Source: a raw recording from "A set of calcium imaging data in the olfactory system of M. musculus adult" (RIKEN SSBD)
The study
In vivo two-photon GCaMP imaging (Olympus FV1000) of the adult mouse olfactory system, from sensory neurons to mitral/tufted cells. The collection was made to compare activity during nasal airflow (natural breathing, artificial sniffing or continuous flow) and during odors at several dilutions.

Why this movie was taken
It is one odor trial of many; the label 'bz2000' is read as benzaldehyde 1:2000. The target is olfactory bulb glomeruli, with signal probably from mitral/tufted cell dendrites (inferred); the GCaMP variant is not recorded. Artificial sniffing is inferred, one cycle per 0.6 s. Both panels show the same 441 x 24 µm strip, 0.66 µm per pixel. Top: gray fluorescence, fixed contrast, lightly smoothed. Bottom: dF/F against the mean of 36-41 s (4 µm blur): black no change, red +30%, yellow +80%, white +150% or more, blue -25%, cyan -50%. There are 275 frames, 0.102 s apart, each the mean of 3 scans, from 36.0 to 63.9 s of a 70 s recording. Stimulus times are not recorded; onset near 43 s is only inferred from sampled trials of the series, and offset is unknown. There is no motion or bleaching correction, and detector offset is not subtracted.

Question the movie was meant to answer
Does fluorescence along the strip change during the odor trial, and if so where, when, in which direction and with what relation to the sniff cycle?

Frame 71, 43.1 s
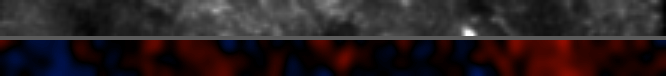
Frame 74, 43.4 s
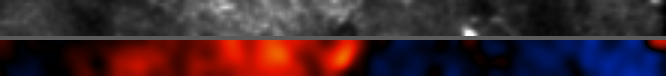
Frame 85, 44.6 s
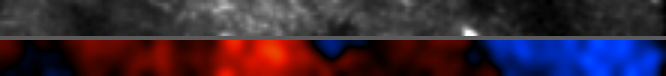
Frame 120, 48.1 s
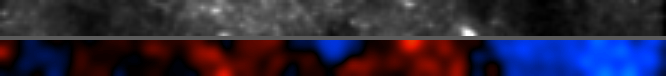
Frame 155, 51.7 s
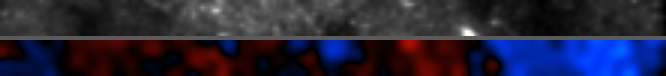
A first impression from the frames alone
Odor removes the airflow rhythm within a single sniff while neighbouring tufts keep pulsing. Seen: the pulse at 43.1 s is present, but those due near 43.7 and 44.3 s are absent. The level then falls to about -20% and the rhythm shrinks to 1-2%, while central and mid tufts still follow the sniff. Loss on the first odor sniff is quick for slowly building lateral inhibition. Inference: loss of both level and modulation suggests reduced input, either through benzaldehyde acting on mechanosensitive sensory neurons or through fast presynaptic inhibition. It could be a case of odor and airflow competing within one glomerulus.

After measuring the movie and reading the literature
Odor nearly silences a strongly airflow-driven bulb region
In the one odor trial available, one part of a mouse's olfactory bulb that had pulsed with every puff of air dimmed and nearly stopped pulsing from the next puff after the odor arrived, while most other parts kept pulsing or pulsed more strongly.

What cannot be tested comes first: there is one odor trial, no sensory-axon signal, no odorless valve trial and no stimulus trace. The cause and the site of the effect are therefore inferred.

What is seen is firm. Before odor the territory to the right of the bright spot pulses more strongly with the 0.6 s sniff than any other, and misses none of eleven cycles. In the companion trial, where airflow was increased without odor, the same-looking territory gives the largest response of the strip. At odor arrival its rhythm collapses: in 6 of 6 tiles, 16 of 16 sniffs from 43.7 to 52.7 s give a pulse smaller than the smallest baseline pulse, against 0 of 19 tiles elsewhere and 0 of 16 sniffs per tile in the airflow trial. The 43.1 s pulse is normal, the trace departs at 43.5 s, and the level decays with a time constant near 0.75 s to -19 to -25%. A small sniff-locked remainder of 1.7-2.0 points persists and regrows later, so 'nearly removes' is exact and 'removes' is not.

Central and mid territories more than double their rhythm at the same frequency, so sniffing did not stop. Motion is at most 0.2 um, and dF and gray panels give the same count. Averaging three scans leaves six frames per sniff for every tile alike and limits timing to 0.1 s. The neighbours are not uniform: mid pauses weakly for about a second, a narrow strip at x 320-350 is excited and then loses rhythm, and the far left does not gain rhythm.

The best reading is odor-evoked suppression that nearly silences an airflow-driven territory. Excitation elsewhere is clear 0.1-0.2 s before the right trace departs, so speed does not argue against inhibition between glomeruli; nor does it prove it, since a loss shows only when the next pulse is due. Regrowth of the rhythm follows the decline of central excitation, but only as a shared trend, and central activity does not predict right pulses sniff by sniff or before odor. The overshoot with enlarged pulses suits a rested sensory input, but disinhibition is also possible. I leave the site open.

The nearest paper opened, PMC11908152, reports mitral/tufted glomeruli suppressed by odors, with benzaldehyde among those tested. PMC6597857, PMC13116878 and PMC7335155 cover suppression under artificial inhalation, airflow-driven basal activity and antagonism in sensory neurons. What remains is a sniff-resolved example in an airflow-dominated territory; the probable source paper, which may show it, could not be opened.

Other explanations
1) Reduced nasal airflow. Against: central and mid rhythms more than double at the same 1.67 Hz. Not excluded for a local change, as no flow trace exists. About 0.04.
2) Valve or mechanical response rather than benzaldehyde. Airflow increase gives the opposite sign, but no odorless control exists. About 0.06.
3) Motion or focus. Against: shifts at most 0.2 um, sharp territorial boundary, reversal with overshoot. Against my reading: the fine pattern changes (right template correlation 0.94-0.95; spot moves 1.4 displayed px, about 0.3 um by the conversion used), so a small axial contribution to the level is possible. About 0.03.
4) Floor, clipping, averaging or excerpting. dF and gray agree on the count. Averaging 3 scans (0.102 s) leaves about 6 frames per sniff and applies equally to all tiles, so it cannot remove one region's rhythm; it limits timing to about 0.1 s. The 36.0-63.9 s excerpt hides how long the overshoot lasts. About 0.02.
5) Site rivals (postsynaptic, presynaptic, receptor level): see best explanation.

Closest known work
Nearest: PMC11908152 (opened at passages). Two-photon GCaMP6f of mitral/tufted glomeruli in awake mice; glomeruli are suppressed by odors, benzaldehyde among those used, and stronger excitation goes with stronger suppression of others. Same: cell class, indicator family, odor, suppression beside excitation. Left as new: sniff-resolved near-loss of an airflow rhythm in the territory that airflow excites most. I saw no such description in the passages read, and the probable source paper may have it.
PMC6597857 (opened at passages): artificial inhalation; suppressed mitral/tufted responses, said to be commoner at 2 Hz (citing Economo et al. 2016). Differs: 0.25 Hz inhalation.
PMC13116878 (opened at passages): airflow drives part of basal glomerular activity, which lets odors decrease it; cites Iwata 2017 for airflow responses in about 50% of glomeruli (sensory axons) and 80% (mitral dendrites).
PMC7335155 (opened at passages): antagonism between odors, and inhibitory responses, in sensory neurons; odor against odor, not odor against airflow.
PMC7378796 (opened at passages): sniff-locking of sensory and output neurons; inhibitory odor responses by patch recording.
PMC3610170 (opened at passages): sniff-locked glomerular mitral/tufted signals.
Not opened: Economo 2016 and Xu 2020; the ids I tried from memory are not in the open collection.

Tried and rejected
'Too quick for lateral inhibition' is rejected as an argument: clear excitation at 43.3-43.4 s precedes the visible right departure at 43.5 s. The reverse claim, that the lag proves inhibition from the excited glomeruli, is also not made: between pulses a loss of input cannot be seen until the next rise is due, so the true onset may be earlier.
Tested and against circuit inhibition from the central territory: no sniff-to-sniff coupling (r 0.10) and no pre-odor coupling (r 0.00, 0.29). One pre-odor correlation goes the other way: in the airflow trial central and right levels rise together (r 0.59).
The mid pause was first read as a clear loss; it is only about 2 SD.
A first registration failed on a software argument and was redone. Not pursued: the mid territory pulses about 110 degrees later than the others in both movies.

